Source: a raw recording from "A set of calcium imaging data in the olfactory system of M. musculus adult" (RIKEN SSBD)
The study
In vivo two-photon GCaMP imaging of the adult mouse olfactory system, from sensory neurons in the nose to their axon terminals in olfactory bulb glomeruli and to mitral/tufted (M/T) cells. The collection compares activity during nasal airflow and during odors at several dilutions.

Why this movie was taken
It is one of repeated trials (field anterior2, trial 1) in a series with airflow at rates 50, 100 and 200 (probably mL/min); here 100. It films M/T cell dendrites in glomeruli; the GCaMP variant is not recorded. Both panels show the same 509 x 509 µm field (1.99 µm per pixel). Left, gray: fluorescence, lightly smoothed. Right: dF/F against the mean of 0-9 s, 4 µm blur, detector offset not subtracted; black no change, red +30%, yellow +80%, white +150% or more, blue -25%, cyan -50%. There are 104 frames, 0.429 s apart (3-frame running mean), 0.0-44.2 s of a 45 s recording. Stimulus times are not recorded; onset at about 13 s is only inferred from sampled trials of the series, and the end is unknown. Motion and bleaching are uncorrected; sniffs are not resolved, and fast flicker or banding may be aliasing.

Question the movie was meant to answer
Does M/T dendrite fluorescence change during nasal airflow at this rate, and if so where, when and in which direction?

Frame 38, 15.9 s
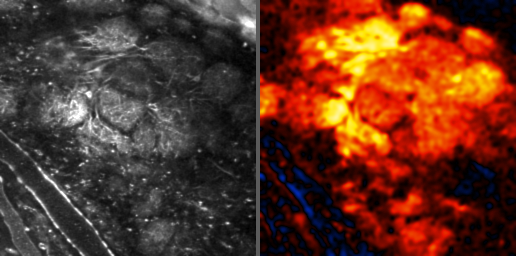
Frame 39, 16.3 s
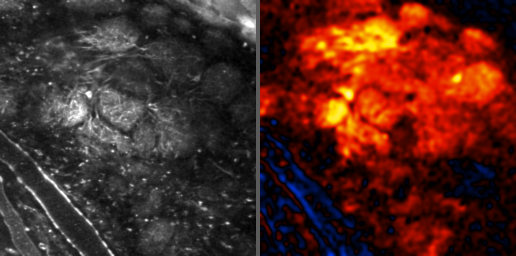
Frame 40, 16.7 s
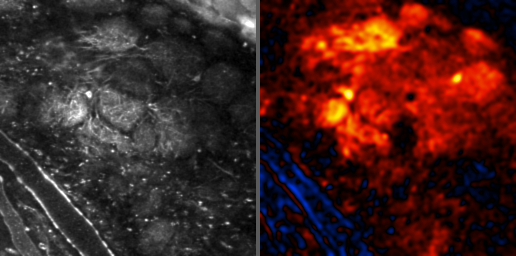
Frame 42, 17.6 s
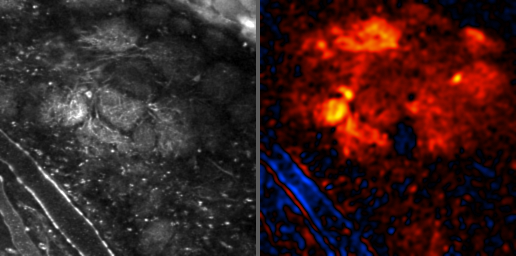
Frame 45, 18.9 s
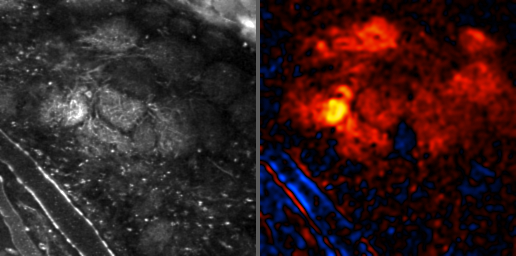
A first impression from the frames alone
A second suppressed site: a patch dims during airflow and brightens after it ends. Frames: while nearly all tufts peak or decay, this patch shows no clear excitation. It is at or below baseline at 15.0-16.7 s and dips again in several frames between 18.9 and 22.7 s. The notes record brightening at about the same place after the collapse (27.5-32.6 s) and a weak return near 39 s, but do not link it to the earlier dimming. Knowledge: M/T cells can be inhibited during a stimulus through periglomerular and short-axon cells, and can rebound when it stops. Inference: a dim glomerulus here may be driven with the opposite sign to most of the field. The dimming was previously put down to blood volume, but its recurrence at one place and later sign reversal fit that less well.

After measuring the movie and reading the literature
A patch dims during airflow, brightens afterwards
In one field of the mouse smell centre, a single patch about the size of a small glomerulus dims slightly while the rest responds to nasal airflow and brightens slightly for about ten seconds afterwards, in all six recordings checked, although the cause is untested.

Nasal airflow excites most of the mitral/tufted dendrites in this field, but one dim patch about 53 µm across behaves differently. After sharing the onset transient it falls below baseline from about 16 s, recrosses it at 24.9-27.0 s, stays above for 10-15 s and returns by the end. Dip and rise occur in 6 of 6 movies at rates 50, 100 and 200 (-2 to -10%, then +6 to +9%). Of 473 discs across the field, only the six on this patch meet both criteria in every movie. This is one patch in one field, presumably one animal.

In the main movie alone the dip is weak and the rise clear. Dip and rise share pixels, also across disjoint trials (r = -0.51). The sharp blue streak in the panel is a thin process that dims separately and was masked.

Could processing have made it? The files are 3-frame running means of one plane, without offset subtraction. Averaging blurs time by about a second and cannot make a ten-second sign change; the offset scales the size, not the sign. Registration is not responsible and there is no black clipping. A single plane cannot exclude a small depth change.

Several measurements go against a purely neural reading. The large-vessel lumen dims in 6/6; removing its time course leaves the rise in 6/6 but shrinks the dip to -0.5 to -2.6% in 4/6. Puncta contrast falls a little during airflow in 5/6. In the rate-50 movie the surroundings also dim. Two other sites brighten late without a comparable dip, and another dips with a late rise in only 2/6, so a rebound caused by earlier suppression is not shown.

Timing by airflow offset is an inference. In five movies the excited tuft collapses together with the patch's reversal. Only the rate-50 movie separates them: the tuft is down at 18.0 s, the patch reverses at 24.9 s. Its half-rise is about 2 s earlier than in the others.

I judge a suppressed-then-OFF glomerulus most likely (about 55%); a vascular or focus dip with a real late rise is the main rival (28%). Inhibition, reduced drive and a breathing change are all untested. The nearest opened paper (PMC13066794) reports inverted OFF responses, including rebound, in M/T glomeruli for odors. What is left is one example with airflow. Iwata et al. 2017 and Wu et al. 2017 could not be read, so even that may be in print.

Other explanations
1. Dip from blood volume or focus, rise from real activity: about 28%. For: vessel lumen dims in 6/6; thin process dims in 6/6; vessel regression shrinks the dip in 4/6; puncta contrast falls 4-10% in 5/6 movies; small y shift during airflow. Against: a local ring does not dip in 5/6; the patch dips in 200_2 although puncta contrast rises 8%; the spatial dip matches the later rise.

2. All haemodynamic or optical: about 10%. For: slow, 5-10% changes; vessel lumen slightly positive late in 4/6. Against: rise survives vessel regression 6/6; control neuropil is negative late, 0/6 and 1/6 movies positive; separate compact sites rise.

3. Late rise as a separate post-airflow wave (breathing, arousal, disinhibition), reaching some glomeruli whatever their earlier sign: about 50% as the cause of the rise; overlaps with the committed reading. For: three sites rise, one with a clear dip. Untestable without a sniff trace; PMC3610170 describes sniff-burst-linked apparent offset responses.

4. Noise or selection: <2%.

5. Scattered tuft light: can add to the onset transient and raise the ring, exaggerating ring-subtracted dips, but uncorrected dips are also negative in 6/6.

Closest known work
NEAREST, OPENED: PMC13066794. Same: two-photon imaging of M/T dendrites in mouse glomeruli; post-stimulus responses anticorrelated with stimulus responses, lasting seconds; it names rebound excitation of glomeruli after suppression. Differs: odors, hundreds of glomeruli. Left as new here: one patch doing this with airflow and no listed odor, and in the same field late rises without a prior dip.

PMC3578271 (opened): OFF responses tied to odor offset by varying duration, and rebound after inhibition in 4/7; odor, juxtaglomerular somata.

PMC8059884 (opened): suppressed M/T calcium usually accompanied by reduced glutamate; odor; no such rebound in passages read.

PMC11908152 (opened): suppressed M/T glomeruli; odor.

PMC6397952 (opened): M/T cells preferring concentration decrements; odor.

PMC13116878 (opened): glomerular basal activity partly airflow-driven; no sign reversal in passages read.

PMC12506969 (opened): airflow discrimination and OB inhibition; cites Iwata 2017 and Wu 2017. PMC6596515 (Wu 2017, airflow patterns in the OB): tried, not open, could already contain this.

PMC3610170 (opened): sniff-linked offset responses in awake mice.

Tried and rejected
Selection and noise: leave-one-out ROIs, disjoint baselines and trials, 473-disc field scan: rejected. Registration artefact: both signs persist unregistered in 6/6: rejected. Thin process alone: masked, diffuse dip remains 6/6. Black clipping: no zero pixels in the patch baseline. Bleaching or drift: returns to baseline. Vessel-linked change: rejected for the rise, not rejected for the dip in 4/6. Uniqueness of the late rise: claim dropped. Suppression-then-rebound as a rule: not supported. First registration run failed on a software argument.

